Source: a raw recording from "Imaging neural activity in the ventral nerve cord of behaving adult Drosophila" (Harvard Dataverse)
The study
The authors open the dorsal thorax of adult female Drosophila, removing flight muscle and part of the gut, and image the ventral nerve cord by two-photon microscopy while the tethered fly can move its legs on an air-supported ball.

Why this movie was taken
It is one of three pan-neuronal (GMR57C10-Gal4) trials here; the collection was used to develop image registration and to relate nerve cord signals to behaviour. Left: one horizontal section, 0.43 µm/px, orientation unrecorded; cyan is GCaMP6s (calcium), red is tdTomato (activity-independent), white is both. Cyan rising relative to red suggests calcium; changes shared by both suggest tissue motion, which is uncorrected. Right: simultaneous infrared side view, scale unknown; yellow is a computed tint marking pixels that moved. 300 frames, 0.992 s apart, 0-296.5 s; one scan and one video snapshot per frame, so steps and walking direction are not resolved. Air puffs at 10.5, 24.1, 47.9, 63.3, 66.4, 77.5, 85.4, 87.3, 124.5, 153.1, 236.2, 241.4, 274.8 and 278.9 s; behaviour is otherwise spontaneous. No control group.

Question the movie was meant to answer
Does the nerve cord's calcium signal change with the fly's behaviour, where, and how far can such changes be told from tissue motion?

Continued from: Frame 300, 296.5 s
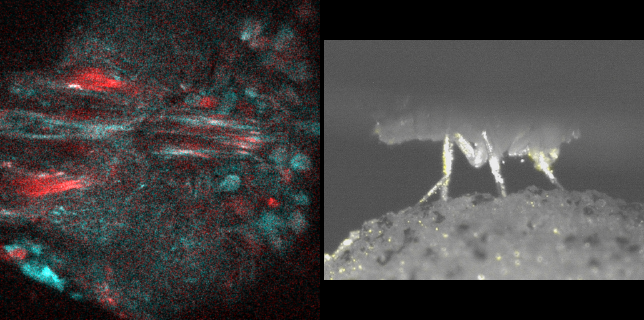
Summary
The ventral nerve cord turns descending commands and leg feedback into motor output, so calcium should rise in its synaptic neuropil when leg circuits work. At rest (0.0, 148.7, 296.5 s) both neuropil lobes were dim in GCaMP6s. Brief leg movements raised them to about 1.5 to 3 times rest (around 16, 48, 55, 78, 86 and 237 s); sustained leg use raised them to 4 or 5 times (27 to 41, 103 to 111, 125 to 136, 157 to 182, 187 to 217, 246 to 259 and 285 to 288 s). Whole-body movement recruited both lobes and the midline; foreleg action left most signal toward the soma-rich end; hind-leg sweeping at 222 to 226 s recruited little. Once the legs were planted, calcium drained with a time constant of about 3 s, probably through falling activity, calcium clearance and slow sensor kinetics. Long axon tracts changed less. All 14 puffs coincided, within about a scan, with some leg movement, only slight at 63.3 s, so they probably triggered it, although air may also push the legs or ball. Other bouts, near 54, 92, 102 and 186 s, began without a recent puff and were probably self-generated.

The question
Largely answered for neuropil. Its GCaMP6s follows leg movement once movement is smoothed over about 3 s (correlation 0.83 over the field), and also rises with movement in the two other pan-neuronal trials. The tdTomato channel rises too in the lobes, by up to about 1.5-fold against up to 5-fold, by a steady tenth of the GCaMP6s gain; this probably reflects light leaking between channels. The strongest evidence is plane-matched: 70.4 to 74.4, 95.2 to 99.2 and 291.5 to 296.5 s for falls, and, nearly so, 148.7 versus 164.6 s for a rise. Location is resolved to neuropil regions and some neurites, not identified cells. Posture slides the tissue along the cord by about 4 to 5 µm during foreleg action (134.9, 182.5 s) and swaps somata (69.4, 259.8 s), so somata and fine fibres are ambiguous. Scanning order makes one lobe seem to lead the other at most onsets, so neither recruitment order nor whether calcium precedes movement can be established. The trials have no control group.

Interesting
1. The active neuropil depends on which legs work. In foreleg action (27.8, 134.9, 201.3, 254.9 s) the soma-ward gain is about 2.3 times that beside the bundles, in whole-body movement about 1.3 or less, and when the hind legs dominate (218 to 221 s) about equal. This could be a foreleg segment at the soma-rich end. Fairly sure of the pattern, which persists among similarly shifted scans though weaker; less sure of identity, since orientation is unrecorded. Test by volumetric imaging with labelled foreleg and hind-leg motor neurons.

2. An oblique, branching neurite reaching the lobe's edge brightens repeatedly in place (77.3, 103.1, 187.4 s), often more steeply than neuropil at the same scan height. It may be a leg motor or sensory fibre. Fairly sure it recurs, unsure of its identity, and its apparent lead over the other lobe is probably scanning order. Test with sparse drivers, faster imaging and leg deafferentation.

3. Something resembling a proboscis extends repeatedly while the fly stands (22.8, 115.0, 228.1, 292.5 s), and leg neuropil stays low or keeps dimming. Feeding-related movement may bypass this plane, as proboscis motor neurons have their dendrites in the brain [PMC7316511]. Moderately confident that leg neuropil does not respond, less so of the proboscis identity. Test with a front camera and sugar-evoked extension.

